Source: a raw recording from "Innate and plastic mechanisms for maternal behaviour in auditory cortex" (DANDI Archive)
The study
The authors image calcium in excitatory or inhibitory neurons of the auditory cortex of female mice while playing pure tones, pup distress calls, or calls morphed to be faster or slower. They ask how much of the cortex's sensitivity to pup calls is innate, and how experience with pups and oxytocin shape it.

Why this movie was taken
It is one of many recordings. NV120 (C57BL/6) is a pup-naive virgin never co-housed with pups, imaged on three consecutive days as a control for hearing calls under the microscope; this is day 1. Pup calls with changed intervals between syllables were played, but sound times are not stored. One grey panel shows in vivo two-photon imaging of a calcium indicator (type not recorded) in excitatory neurons; brighter means more calcium, which rises with firing. The clip covers 0 to 58.11 s (228 frames, 3.9 per second), an excerpt from raw frames 505-738 of 1220. A 7-frame (1.8 s) running mean and smoothing blur fast events; fine grain is photon noise. Contrast is fixed; motion and bleaching are uncorrected. Scale is not recorded; the view may be rotated or mirrored. The excerpt was not chosen for its content and may be uneventful.

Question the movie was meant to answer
Do excitatory neurons in a pup-naive female's auditory cortex change in brightness while tempo-morphed calls are played, and if so, which ones, when and how strongly?

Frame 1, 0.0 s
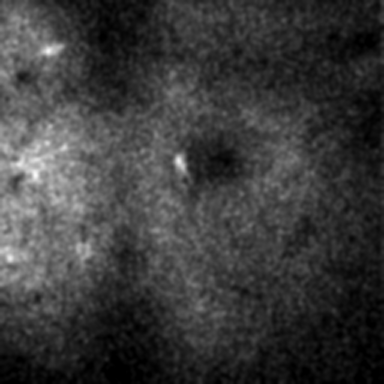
The excitatory neurons of this auditory cortex sit in neuropil, a dense mesh of their own dendrites and axons mixed with processes of other cells, and blood vessels run through it. Thalamic and cortical inputs depolarise a neuron. When it spikes, voltage-gated channels admit calcium, the indicator binds it and brightens, then dims over about a second or more as pumps clear the calcium. In other work, mothers and pup-experienced virgins show time-locked firing to pup calls in left primary auditory cortex, whereas naive virgins largely do not (reviewed in PMC13321355), and only a few percent of auditory cortical neurons fire strongly to any one sound (awake rats, PMC2214813). The experiment probes which cells of this naive female fire to calls with altered syllable intervals.

At the start, most of the tissue looks quiet: a diffuse neuropil glow, strongest on one side, with few somata standing out. One small ring with a dimmer centre is probably a soma whose indicator stays out of the nucleus. Branching bright streaks in the brightest patch may be dendrites. Two compact bright spots could be active cells, or overfilled cells or debris that are always bright; only change over time can separate these. The dark round gap and broad dark bands are probably vessels or their shadows, so dimness there says little about firing.

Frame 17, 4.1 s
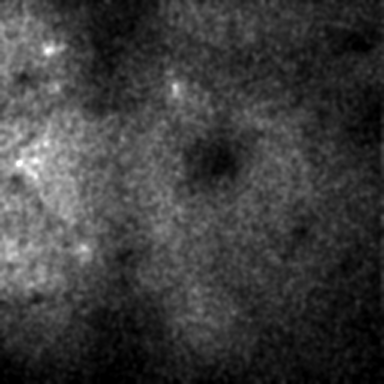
Individual excitatory neurons or their processes are probably firing sparsely and at different times, while the surrounding neuropil keeps much the same glow until about 3.6 s. The compact spot beside the dark gap fades into the background within about 2 s, as expected when pumps clear calcium after a burst that began before the clip. As it disappears, a small point lights up in the brightest patch, is strong from about 1.8 to 3.8 s and has dimmed somewhat by 4.1 s. From about 3.8 s two more sites begin to brighten almost together, one above the gap and a fainter one below the steady upper spot, and the neuropil starts to brighten with them.

This separates the two original spots: the one beside the gap was transient, whereas the upper one stays bright and may be a steadily bright cell or debris. The gap and the upper spot hold position, which argues against a large sideways shift, though slight focus drift could contribute. These sites are small enough to be dendrites, or somata caught near their edge. Without sound times, call-evoked and spontaneous firing cannot be told apart.

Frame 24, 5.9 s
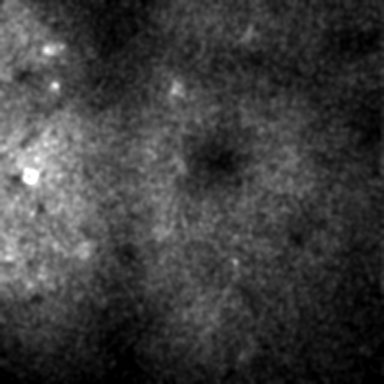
One excitatory neuron in the brightest patch fires strongly, probably in a burst. Its small ring is faint at 5.4-5.6 s, then becomes the brightest object in view at 5.9 s. The dimmer centre fits a soma with indicator kept out of the nucleus, so this is the clearest cell-body response so far. Because the running mean dilutes each raw frame, so abrupt a step implies a much larger underlying calcium rise, and the true onset probably lies up to 0.8 s after the visible jump.

Before this, two separated sites rise together: the spot below the steady upper one and the site above the gap both climb from about 3.8 s, peak at 5.1-5.4 s and are falling by 5.9 s. The neuropil on both sides of the dark band brightens with them, by about 7% at 5.1 s, then starts to fall as the soma jumps. This fits a wave of shared input or population firing followed by a local burst. In visual cortex, neuropil calcium fluctuates coherently over at least 200 µm (PMC5519560). The earlier point in the patch fades by about 5 s.

Faint streaks and small dark spots also change, so brain movement could contribute to the shared rise, but it hardly explains the soma's jump. Whether a call drove any of this is unknown.

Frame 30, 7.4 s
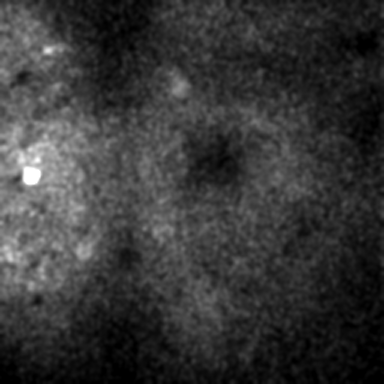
The soma in the brightest patch keeps its calcium very high: its dimmer centre fills in by 6.1 s and the whole cell stays at the top of the display range through 7.4 s. Clipping hides whether calcium is still climbing, level or already falling. The filled centre therefore need not mean calcium or indicator entered the nucleus. Nor does the plateau prove continued firing, since one strong burst, slow indicator decay and the running mean could together hold it up this long.

Two small spots beside this soma become clearer from about 6.7 s. They could be its proximal dendrites carrying the same calcium rise, or separate processes; no continuous link is visible. The neuropil farther away dims while the soma stays bright, falling from its peak at 5.1 s to slightly below its usual level by 7.4 s, so the soma's response outlasts the shared rise.

Elsewhere, the spot below the steady upper one fades to a faint remnant by about 6.9 s, consistent with calcium clearance, while the site above the gap becomes broader and rounder by 7.4 s, perhaps a weakly active soma or slight focus drift.

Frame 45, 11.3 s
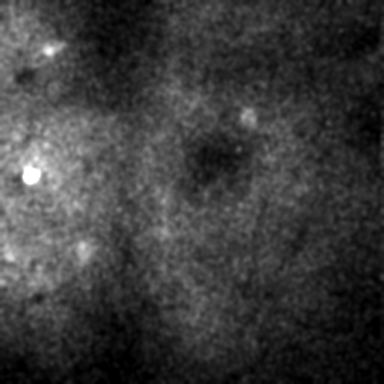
The soma in the brightest patch probably fires a second burst before it has cleared the calcium from the first. Its clipped area shrinks from 7.7 s, and by 9.2-9.5 s only a small part of the cell remains near the ceiling, so calcium was falling as pumps cleared it. At 9.7 s the cell jumps back, as abruptly as before, and it stays clipped through 11.3 s. Slow decay of a single burst cannot explain that rebound. A brief focus shift could contribute to the dip, but the rounded site at the lower edge of the patch does not dim with it. The two rises, about 4 s apart, could follow successive calls or be spontaneous.

Elsewhere activity remains sparse and staggered. A small point to one side of the soma peaks near 10.0 s and is nearly gone by 10.8 s. The site above the gap fades by 10.8 s, then a small, soma-like spot at the gap's edge appears by 11.3 s, probably a different neuron starting to fire. The neuropil does not surge with the soma's rebound, but across the field it brightens by about 3-5% between 10.2 and 11.3 s, as the gap-edge cell appears. That timing could reflect shared input or slight brain movement.

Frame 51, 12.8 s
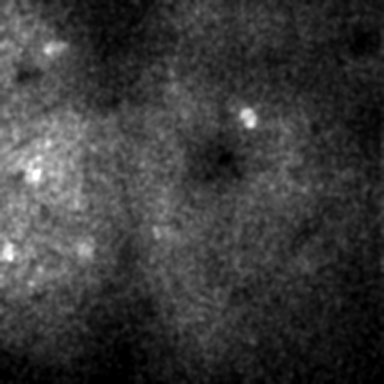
Activity shifts between excitatory neurons: one clears its calcium as another reaches a strong response. The soma in the brightest patch shrinks from a fully clipped disc to a small bright core by 12.8 s, so calcium removal now outpaces entry and its second burst has probably ended.

Meanwhile the soma-like cell at the gap's edge brightens steadily to about 12.3 s and stays high at 12.8 s, its slightly dimmer middle fitting indicator kept out of a nucleus. This climb takes about as long as the running mean, so the real rise could have been an abrupt burst. A site at the outer edge of the patch also strengthens from about 12.0 s and is strongly bright by 12.8 s, probably another cell starting to fire. A faint pair of spots nearer the gap emerges.

The upper spot, earlier called steady, softens slightly and fine streaks change, so focus drift may contribute to the weaker changes. The shared brightening of the neuropil peaks near 11.8 s, during the gap-edge cell's climb, and is over by 12.8 s. The two cells may therefore have received partly shared input, or their staggered timing could reflect different call preferences or spontaneous firing.

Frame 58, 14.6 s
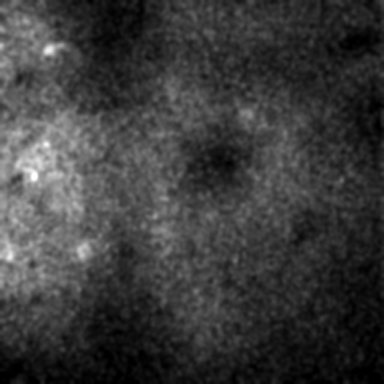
The neuron at the gap's edge returns most of the way to baseline, probably because its burst has ended and pumps are clearing its calcium. It has already lost over a third of its rise by 13.3 s, most of it by 13.8 s, and is a faint smudge at 14.6 s, so its visible response lasted roughly 3 s. The fall takes little longer than the running mean, so the true decay could be faster than it looks; an abrupt burst followed by decay over about a second would fit.

Tissue movement may have steepened this fall. Around 13.8 s fine streaks rearrange, the gap's darkest core broadens, and the upper spot later resolves into a point with a curved tail, perhaps a process entering focus.

The soma in the brightest patch keeps only a small bright core, with no third strong burst evident. The site at the patch's outer edge peaks at 13.1 s, about 0.8 s after the gap-edge cell, then loses most of its added brightness by 14.6 s. It gave a brief response of its own on top of a bright baseline, probably a burst in another cell. The faint pair nearer the gap blurs into neuropil, which was weak evidence of firing anyway.

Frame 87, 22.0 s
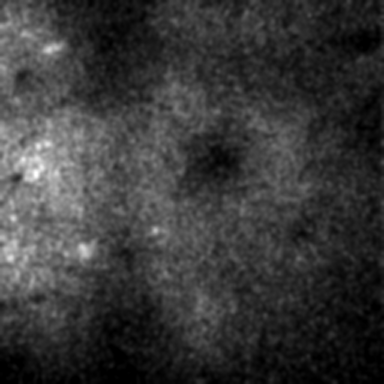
The excitatory neurons fall into a quieter spell, with no burst as strong as the earlier ones in these frames. The soma in the brightest patch interrupts its decline: its small core broadens again to about 15.6 s, a weak third rise, then weakens through 17.2 s and breaks into small faint spots by 19.5 s as clearance finishes. The neuropil across the field brightens by about 4% at the same time, peaking at 15.4 s, so shared input or slight movement could lie behind the small rise. By 22.0 s the soma forms a small bright ring again, with a dimmer centre, well below its former plateau. That could be weak firing or a return toward focus, since nearby fine spots also sharpen.

The small point beside this soma, the one that lit up in the first seconds, brightens again moderately near 18 s and fades after 19 s, probably a process or small soma firing a second time.

The neuron at the gap's edge fades into neuropil by about 18.4 s. Between patch and gap, a faint smudge visible since about 17-18 s tightens into a point by 22.0 s, perhaps a process gaining calcium or coming into focus. The site at the patch's outer edge stays visible at a fluctuating baseline after its response near 13 s.

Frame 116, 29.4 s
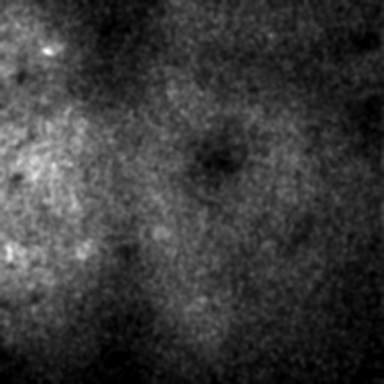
The excitatory neurons stay in the quieter spell, and no cell repeats the strong calcium rises seen before about 13 s. The patch soma's weak ring at 22.0 s did not lead to a burst: it loses its outline by 23.3 s, leaves one or two bright points from 25.6 to 28.2 s, and merges into the surrounding glow by 29.4 s. That fits calcium near baseline, with any firing too sparse to stand out. The neuropil also stays within a few percent of its usual level, with only a slight rise near 26 s.

Between patch and gap, the small point fades after 22.0 s, then a smudge returns by 26.9 s and rounds into a dim, soma-sized disc by 29.4 s. It could be a weakly active cell body, but the change from point to disc suggests slow axial drift bringing a different part of a cell into focus. The site at the patch's outer edge fluctuates, with modest rises near 23 and 28.5 s, well short of its response near 13 s. It is visible at rest, and weak firing or focus could account for these changes.

If calls continued here, they evoked no strong visible response in these cells, but without sound times this lull cannot be read as insensitivity.

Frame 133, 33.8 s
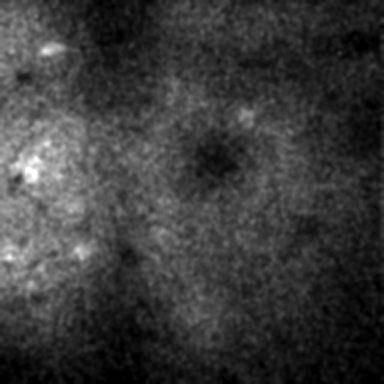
The lull ends as at least one excitatory neuron in the brightest patch probably resumes firing. At or very near the earlier active soma, a faint ring emerges from the glow around 30-31 s, becomes compact by 32.3 s and strengthens through 33.8 s. This rise takes 2-3 s, longer than the running mean alone would impose on a single abrupt step, so calcium probably builds over repeated spikes. The ring stays below the earlier clipped plateau, suggesting a weaker response so far.

At the gap's edge, a small soma-like spot appears at 33.0 s and is clearer by 33.8 s, at the site of the neuron that fired near 12 s, so the same cell is probably starting to fire again after the first. Meanwhile the dim disc between patch and gap fades after about 31.7 s, and the site at the patch's outer edge stays visible near its baseline.

The upper spot stretches into a streak by 33.8 s, so axial drift may contribute to these changes. The neuropil changes little until 33.3 s and is only about 1% up by 33.8 s, and the rises cannot be tied to calls.

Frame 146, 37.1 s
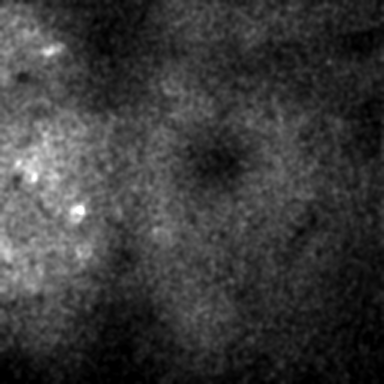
A second excitatory neuron in the brightest patch, on the side toward the gap, probably fires strongly as the ring-shaped cell from 33.8 s partly quiets. Its soma is barely distinguishable until 35.3 s, stands out by 36.1 s and becomes the brightest cell by 37.1 s, with a dimmer area inside its rim. This climb is short enough for the running mean to have spread out one abrupt burst.

The earlier ring holds its brightness to about 34.8 s, then its brightest area shrinks to a small point, but the cell stays well above its resting level through 37.1 s, so calcium entry has dropped rather than stopped or clearance is incomplete. The small point beside it brightens again from about 36.6 s, as it did in the first seconds and near 18 s. The spot at the gap's edge fades by about 36 s, so its weak rise was brief.

Around 35.3-36.1 s, a nearby bright blob turns into a hollow ring and a dark streak appears beyond the gap, suggesting a focus shift. That may exaggerate these changes, but the new cell keeps brightening afterwards while the hollow ring dims, which favours firing. The neuropil is only about 2% brighter between 34.3 and 36.4 s, and back to its usual level as the new cell peaks.

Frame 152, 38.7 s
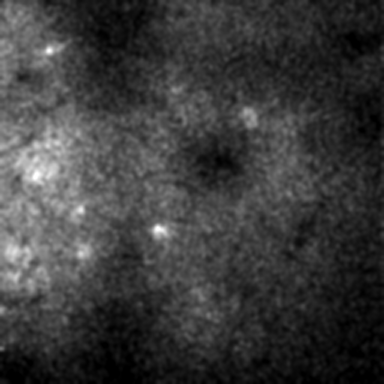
Two excitatory neurons outside the brightest patch probably begin firing almost together as the patch cell that peaked near 37.4 s clears its calcium. That cell holds near its maximum to about 37.6 s, shrinks from 37.9 s and is a small weak spot by 38.7 s, so calcium removal now exceeds entry.

Between patch and gap, a cell only faintly outlined until 37.9 s brightens at 38.1 s and becomes the brightest object by 38.7 s. It lies at or near the earlier dim disc, making a real soma there more likely than drift alone. At the gap's edge, a ring-shaped soma emerges from 38.1 s but stays much dimmer. The neuropil on both sides of the dark band brightens in the same half second, by roughly 4-5% from 37.9 to 38.7 s. Matching onsets in two cells and the neuropil suggest shared input, perhaps a call or a spontaneous population event; the running mean blurs their order.

Fine dark lines appear and a nearby hollow ring fills in, so brain movement may contribute to the shared change, though it hardly explains the strong cell's continuing rise.

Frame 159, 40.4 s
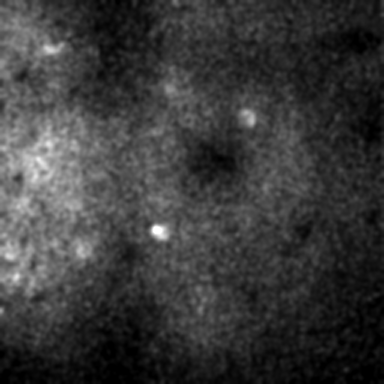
The excitatory neuron between the patch and the gap holds its calcium high, probably because one strong burst or continued firing keeps entry ahead of clearance. Its bright core grows until about 39.4 s, then stays clipped through 40.4 s over a slowly shrinking area, with a dimmer shoulder on the side toward the gap. Clipping and the running mean limit how far its calcium can be followed.

The neuron at the gap's edge strengthens markedly to about 39.4 s, reaching roughly two thirds of its response near 12.3 s, and has begun to dim slightly by 40.4 s. The two cells began together and remain active together but differ in brightness, which could reflect unequal spiking, indicator level or focus. The neuropil brightening that began with them peaks at about 5% near 39.4 s and is gone by 40.4 s, so the shared event is shorter than the cells' responses. It supports shared input without proving it.

The patch neuron that peaked near 37.4 s finishes its visible response, its remnant merging into neuropil by about 39.4-39.9 s. A bright point higher in the patch also fades, but fine texture changes there and the upper spot becomes a curved streak, so drift may contribute.

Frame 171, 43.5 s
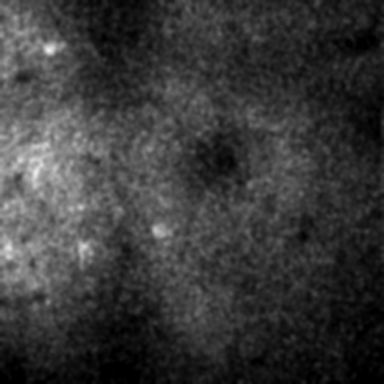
The two neurons that began firing almost together at about 38 s now clear their calcium, so entry has dropped below removal and both responses are probably ending. The ring at the gap's edge dims gradually from about 41.0 s and merges into neuropil by 43.0-43.5 s. The stronger cell, between patch and gap, stays clipped until about 42.0 s, shrinks by 42.5 s and falls to a moderate, soma-sized disc by 43.5 s.

This staggered fading need not mean that one cell stopped firing earlier: clipping hides the start of the strong cell's decay, and the weaker cell has less calcium to lose before it disappears. The earlier suggestion of shared input remains untested.

A cell at the patch border facing the strong cell extends a short process by 43.0-43.5 s, probably a dendrite coming into focus, because patch streaks and the upper spot also change shape. Such drift could speed the apparent decays. No new strong response or neuropil-wide surge appears.

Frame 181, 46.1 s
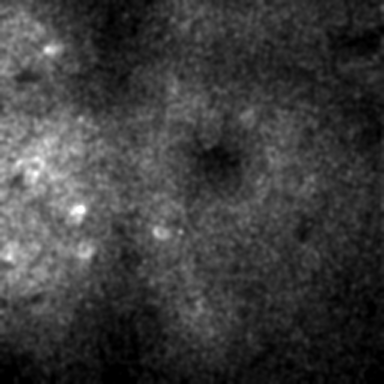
A neuron at the gap-facing side of the brightest patch probably fires a burst, at or near the cell that peaked near 37.4 s. It is barely distinguishable at 44.0 s, forms a small point by 44.3 s, and reaches the display ceiling by about 44.8-45.3 s, staying there through 46.1 s. The running mean could have spread one abrupt calcium rise over this climb. Only one side of the cell is clipped, with a dimmer lobe beside it, perhaps the rest of the soma lying partly out of focus.

The neuron between patch and gap stops dimming and becomes a moderate ring with a darker centre. Its clearance may be nearly complete, leaving baseline fluorescence, or weak firing may offset it. The patch-border cell loses its apparent process and also turns into a ring, and another faint ring sharpens within the patch. These shape changes suggest a focus shift, which could exaggerate the new response but hardly explains its large rise. The neuropil brightens after the cell has begun to fire, by about 3% at 46.1 s, so this burst does not simply follow a shared surge. A call trigger remains untested.

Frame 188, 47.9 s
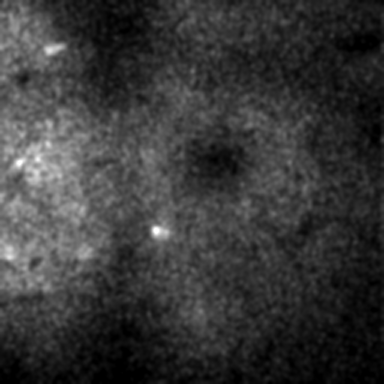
Activity probably passes from one excitatory neuron to another again: the gap-facing patch cell quiets as the neuron between patch and gap fires anew. The patch cell stays near the ceiling to 46.6 s, drops by 47.1 s and is almost lost in neuropil by 47.9 s. The other neuron remains a moderate ring that dims slightly to 47.1 s, then brightens on one side from 47.4 s and is the brightest cell by 47.9 s, so its earlier clearance was followed by a new calcium rise.

These two cells peaked in the same order around 37-39 s, about 9 s earlier. That could reflect repeated calls driving each with a different delay, but two repeats could be coincidence. Recurring movement is a serious alternative: the upper spot again becomes a streak, dark spots and lines appear from 47.1 s, and the patch cell's fall is fast for calcium clearance.

The small point beside the first active soma also brightens from 46.3 s, nearly as strongly as in the first seconds, and is still bright at 47.9 s. It rose near 37 s too, again alongside the gap-facing cell, so this process or small soma fires repeatedly. Its abrupt plateau is about as long as the running mean, so the real event may have been very brief. The neuropil dims from its small peak at 46.1 s as these changes occur.

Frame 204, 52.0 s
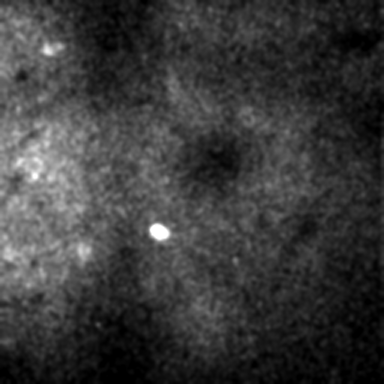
The neuron between patch and gap probably fires in at least two phases, adding calcium faster than it can be cleared. The first phase carries it up to about 48.9 s, mostly on one side of the cell, and it dims slightly to 49.4 s. It then brightens again through 49.9 s, is clipped across most of its soma by 50.7 s and stays clipped, slightly larger, to 52.0 s. A first rise, a brief dip and a second, stronger climb fit renewed or faster spiking better than one burst, though the running mean blurs the timing. Clipping hides whether calcium is still rising.

The cell keeps its position while it brightens and the upper spot changes only modestly, so movement, a serious alternative at 47.9 s, now seems a weaker explanation for this response.

Within the patch, the small point fades by about 49.9 s, and a faint ring with one brighter rim spot emerges from 50.7 s, perhaps a soma firing weakly or entering focus. A bright site at the patch's outer edge dims by about 51 s. The neuropil changes by less than 2% until 51.7 s, so this strong response is not part of a shared surge, and a call trigger remains untested.

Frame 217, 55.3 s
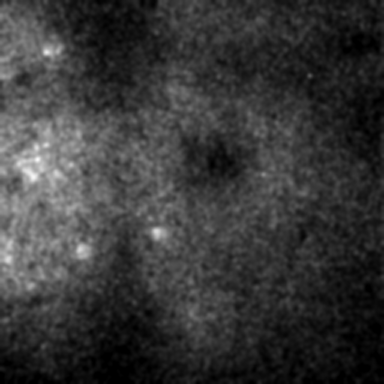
The neuron between patch and gap has probably stopped its intense firing, because pumps now clear its calcium faster than spikes add it. The soma stays clipped to about 53.0 s, shrinks by 53.8 s and dims to a moderate spot with one brighter side by 55.3 s. Clipping hides the start of the decline, so firing may have ended earlier. Its position hardly changes and the neighbouring patch-border cell stays visible as a disc, which favours calcium clearance over a general loss of focus.

No other cell takes over. The gap-facing patch cell peaked near 37 and 45-46 s, so a regular repeat would be due around 54-55 s; its absence weakens the idea of a fixed sequence, though cortical responses can fail on individual trials.

Within the patch, the faint ring breaks into small spots, and the outer-edge site sharpens to a compact point by about 54.3 s without gaining brightness overall, which suggests focus more than firing. The neuropil is slightly bright to about 54.3 s, then dims across the field by about 4-5% by 55.3 s. This shared fall may reflect quieter population firing or movement, but it is far too small to explain the neuron's decline.

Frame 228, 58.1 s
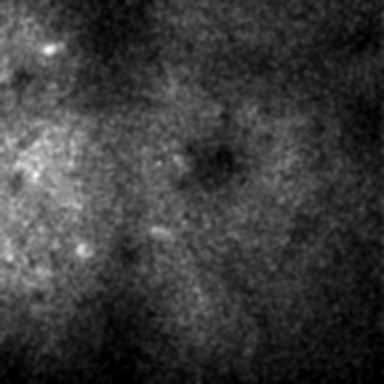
The neuron between patch and gap probably returns close to its resting calcium, with pumps removing what its last burst admitted. Its bright side weakens steadily to a faint smudge by 56.3 s, then a short streak remains to 58.1 s, perhaps its rim or a process left in focus. Axial drift probably helps, because the upper spot tightens into a bright point with a tail and dark spots sharpen in the patch.

No strong burst follows. Beside the gap, a faint elongated spot emerges around 56.3-56.8 s, peaks near 57.4 s and persists. It lies at the site of the compact spot that was fading as the clip began, and has the same shape at about half the brightness, so it is probably the same structure active again. A point in the patch sharpens from 57.1 s; that could be weak firing or a focus change. The patch-border cell stays bright, consistent with high baseline fluorescence. The neuropil reaches a low near 56.3 s and recovers by 58.1 s.

Across the clip, a handful of neurons and small processes brightened strongly for a few seconds, some in turn and some together, while the neuropil rose and fell across the field by several percent, most clearly near 5, 15 and 39 s. That shows sparse cellular activity over small shared fluctuations in this naive cortex, but not whether calls drove either.

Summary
Excitatory neurons in this naive auditory cortex fire when their inputs depolarise them enough. Each spike admits calcium that brightens the indicator, and pumps then clear it. Strong activity was confined to a few cells and small processes. Two separated sites rose together from 3.8 s and peaked at 5.1–5.4 s. One soma in the brightest patch then jumped at 5.9 s, dimmed to 9.5 s, rebounded at 9.7 s and declined by 12.8 s. A neuron at the dark gap's edge peaked at 12.3 s and a site at the patch's outer edge at 13.1 s. From about 14.6 to 30 s no strong burst was visible. A weaker ring then strengthened at or near the first soma through 33.8 s, and a second patch neuron, on the gap-facing side, peaked near 37.4 s. The neuron between patch and gap and the gap-edge cell rose together from about 38.1 s and cleared most of their calcium by about 43.5 s. The gap-facing patch cell fired again at about 45–46 s. The between-patch-and-gap cell rose from 47.4 s in two phases, stayed clipped through 53.0 s, and had dimmed strongly by 56.3 s. The neuropil brightened and dimmed together across the field by several percent, with peaks near 5.1, 11.8, 15.5, 39.2 and 46.1 s.

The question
The movie answers it partly. Excitatory neurons clearly changed brightness, most convincingly four somata: the patch soma (5.9–12.8 s, with a weaker ring at or near it at 33.8 s), the gap-edge cell (12.3 s, weaker at 33–36 s and 38–43 s), the gap-facing patch cell (37.4 and 45.8 s), and the cell between patch and gap (38.7–42.0 and 47.6–54 s). Smaller sites, perhaps processes or somata caught near their edge, also rose clearly: below the upper spot and above the gap (both near 5 s), beside the patch soma (1.8–3.8, 18, 37 and 46–48 s) and at the patch's outer edge (13.1 s). The patch soma, the gap-facing cell and the cell between patch and gap reached the display ceiling for seconds, so their true peak strength is unknown. The gap-edge cell did not clip: its three rises were in the ratio of about 100:25:65. Drift, clipping and the running mean limit timing and weaker events. Whether calls drove any response is not answered, because sound times are missing, nor is tempo preference or any effect of inexperience.

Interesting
1. Some cells fired in turn, others together, over shared neuropil fluctuations. Pairs began together near 3.8 and 38.1 s, each time as the neuropil brightened by 5–7%. This suggests shared input, perhaps calls or spontaneous population events; coherent neuropil fluctuation is known in visual cortex (PMC5519560). The gap-facing cell twice peaked before the between-patch-and-gap cell, but in other same-day recordings of this field the two overlap, swap order or fire alone, so a fixed sequence is unlikely. I am fairly sure the neuropil changes are shared, but brain movement could add to them. Test it with motion-corrected trials aligned to sound, compared with shuffled event times.

2. The gap-edge cell responded strongly at 12.3 s but weakly at 34 s, and at about two thirds of its first size at 38–43 s while its partner was clipped. Its gain may vary with tempo, adaptation or arousal. I am moderately sure of the size difference, though focus could contribute. Test it with motion-corrected, repeated calls plus pupil and running measurements.

3. A spot beside the gap, bright at 0.0 s and gone within 2 s, returns at the same site and with the same elongated shape at 57.4 s, about half as bright. A site at the same place also brightens for a few seconds in other same-day recordings of this field, so it is probably one recurrently active process or cell, possibly alongside a vessel. I am moderately confident that it recurs and unsure what it is; drift could still reveal it. Test it with a structural co-label, vessel dye and volumetric imaging.

